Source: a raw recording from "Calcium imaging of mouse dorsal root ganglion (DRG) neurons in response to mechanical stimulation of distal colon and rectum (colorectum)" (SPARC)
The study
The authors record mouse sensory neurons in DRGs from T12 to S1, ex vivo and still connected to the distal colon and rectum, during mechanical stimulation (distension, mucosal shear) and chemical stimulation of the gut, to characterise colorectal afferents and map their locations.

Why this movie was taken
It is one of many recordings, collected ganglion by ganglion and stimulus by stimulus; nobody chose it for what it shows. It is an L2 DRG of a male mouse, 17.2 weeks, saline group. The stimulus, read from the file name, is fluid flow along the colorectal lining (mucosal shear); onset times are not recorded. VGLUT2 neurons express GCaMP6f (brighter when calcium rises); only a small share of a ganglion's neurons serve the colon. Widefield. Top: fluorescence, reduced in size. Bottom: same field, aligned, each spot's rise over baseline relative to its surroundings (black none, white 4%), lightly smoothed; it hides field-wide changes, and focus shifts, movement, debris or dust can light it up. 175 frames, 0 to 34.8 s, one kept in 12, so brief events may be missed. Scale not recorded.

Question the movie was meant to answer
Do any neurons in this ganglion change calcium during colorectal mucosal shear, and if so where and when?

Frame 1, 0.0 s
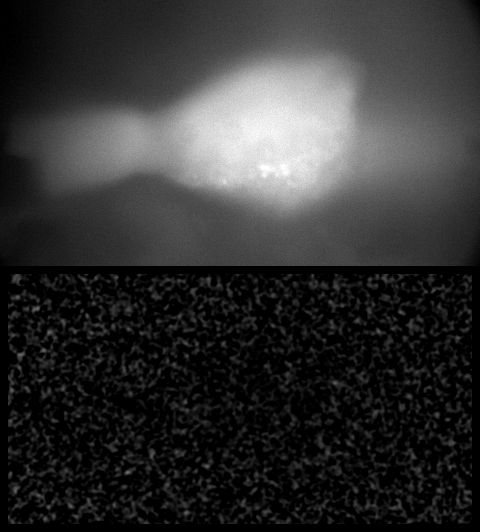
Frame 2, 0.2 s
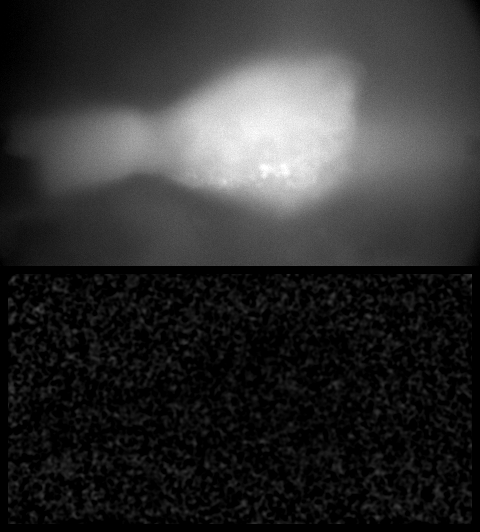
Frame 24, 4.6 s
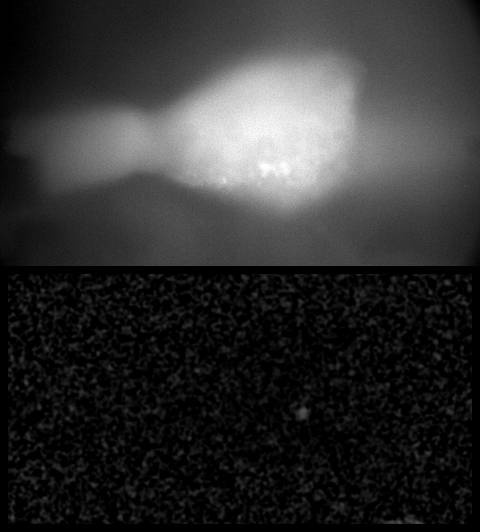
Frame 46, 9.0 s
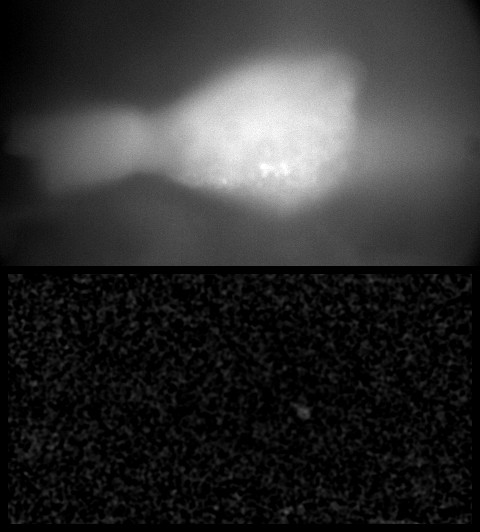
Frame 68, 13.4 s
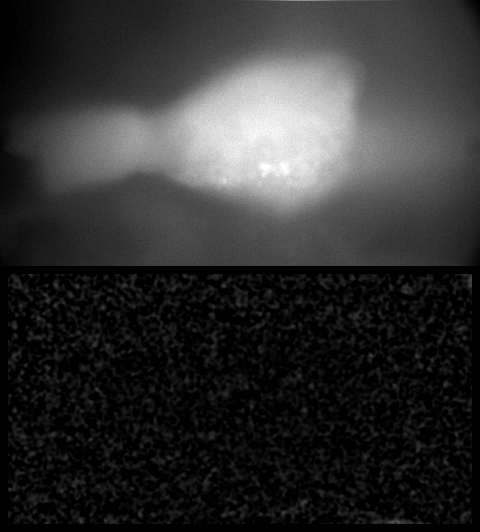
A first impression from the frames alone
One neuron begins a ten-second calcium bout about two seconds before the ganglion jerks. Seen: the rise starts at about 2.2 to 2.4 s, stays at about 1.5 to 2% until 9 s and runs down by about 12.4 s, always in one place, while the sharp marginal somata keep their contrast. The ganglion is displaced only at 4.6 s. Established: GCaMP6f fades within a second or two after a brief burst, so a plateau this long needs repeated calcium entry. Inference: if the jerk marks flow onset, the bout started spontaneously or from an earlier event such as filling of the gut, and shear at most prolonged it. A smooth passage through the jerk, with no step in the signal, would favour ongoing activity over a response to flow.

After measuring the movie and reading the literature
Nerve cell active before gut flow probably began
In a mouse spinal ganglion still wired to the gut, one nerve cell body began a ten-second calcium rise about two and a half seconds before the tissue jerk that probably marks the start of fluid flow, so flow probably did not start it, although one cell in one recording cannot show what did.

What started this neuron is untested: there is no valve log, no-flow recording or repeat trial of this field. What is seen is one soma, in one recording, whose calcium rises before the tissue jerks.

A round spot at x=303, y=146 in an L2 ganglion rises from about 1.8 s (95% 1.6-2.1), holds at 1.6-2% until about 9 s and is back at baseline at 12.4 s. It is over ten times the scatter of random spots and no other site in the ganglion comes near it. Weaker bouts follow at 13-14.6, 17-20 and 21-25 s, and the cell is quiet after 26.4 s.

The ganglion jumps at 4.6 s and relaxes at 26.4 s. I infer that this marks flow: a second shear run jumps and relaxes at the same frames, distension first moves at about 4.8-5 s, an L5 shear run shows the same 22 s displacement, and the acquisition program drives the valves. The neuron then leads flow by about 2.5 s and shows no significant step at the jerk.

Could processing have made it? It is in the unprocessed panel. Frame noise is uncorrelated, so averaging did not move the onset earlier. One frame in 12 was kept, so times are good to about 0.2 s; the record and paper give different frame rates, which would rescale seconds but not the order. The spot moved with the tissue across the jerk, contradicting dust at about 4 SE, though by more than predicted.

Against my reading: contrast in the marginal cluster and low edge dips slightly near onset (2 of 15 uncorrected tests), and two regions dim for one frame at 2.0 s. These could mark a faint mechanical event, though no region shows a significant displacement step then. Activity also ends with flow. And 0 of 4 other timeable movies show a cell rising early; two have spots already raised at the start, unexplained. The margin loses about 5% contrast after the jerk, so the first reader was wrong there.

Single spikes give 1.3 s transients here, so the plateau implies repeated firing. Ongoing activity is the best reading, about 65%; an unseen gut event, about 23%. Whether shear prolonged it, and whether the cell serves the colon, is unknown.

The source text read does not report it. Basal discharge of mouse colonic afferents is established (PMC4983623), as is spontaneous DRG activity. This adds one probable instance and a caution: a cell active during shear need not be a shear responder.

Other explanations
1. Response to an earlier mechanical event that hardly moves the ganglion (filling, valve, gut contraction): about 23%. For: the faint contrast and brightness changes at 1.4-2.2 s; tissue at lower right moves and brightens at 3.4-3.6 s, with noisy hints from 3.0-3.2 s. Against: no displacement step at frame 12 in any of 5 regions (smallest p 0.076); the clear lower-right movement is over 1 s too late; no matching event in the second shear run.
2. Shear prolonged or re-triggered firing that had begun earlier: compatible with either reading and not testable here. For: the bouts lie within the flow window and end with it. Against: the signal fell from 9 to 12.4 s while flow continued.
3. Movement, focus or dust: about 5%. Against: the pre-jerk rise at the target is 1.03% when no other ganglion spot changes by more than 0.25%, even high-contrast ones; a larger contrast loss at the jerk (about 5%) makes no significant step; the spot follows tissue, not camera. For: the faint contrast change at onset, and a shift larger than predicted.
4. The jerk is not flow onset, or flow began before 2 s unseen: about 5%.
5. Response to flow starting at 4.6 s: about 2%.

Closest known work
Nearest: PMC4983623 (opened, passages): mouse colonic afferents have basal discharge without pressure change, about 3 spikes per s in whole nerve at 3 months. Same kind of activity; electrode on nerve, not a soma. Left as new: only one more probable instance, seen in an L2 soma just before a shear run.
PMC11017743 (opened, passages): GCaMP6s imaging of spontaneously active L4 DRG neurons in vivo, 7.9% in saline controls; different ganglion and indicator.
PMC7991386 (opened): same preparation and indicator; the text read reports evoked responses only.
PMC6513768 (opened): 2019 version, L5-S1, transients back to baseline in 1-2 s; no pre-stimulus bouts in passages read.
PMC3791392 (opened, passages): ongoing calcium transients in stretched afferent endings in mouse colon; endings, not somata.
PMC6971316 (opened, passages): subtracts baseline splanchnic firing before distension.
PMC6288476 (opened, word search): no match.

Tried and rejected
- First dust test: inconclusive as I first reported it, because I had the sign of the dust prediction wrong; replaced by the camera-coordinate test, which contradicts dust.
- Static darkness as a dust test: known rings are not separable by it.
- L5 candidate 338,157 before the jerk: bright/dark pair, a moving object.
- Distension candidate 267,137: on a dust ring by eye and follows displacement.
- Same soma in distension: weak event at 28-30 s, about 3 px away and broader; same cell or a neighbour.
- Step at the jerk: not significant.
- Lower-right movement at 3.4-3.6 s as trigger: too late.
- Displacement step at onset: none in 5 regions; contrast changes are weak and uncorrected.
- T12 flow timing: no clear jerk.

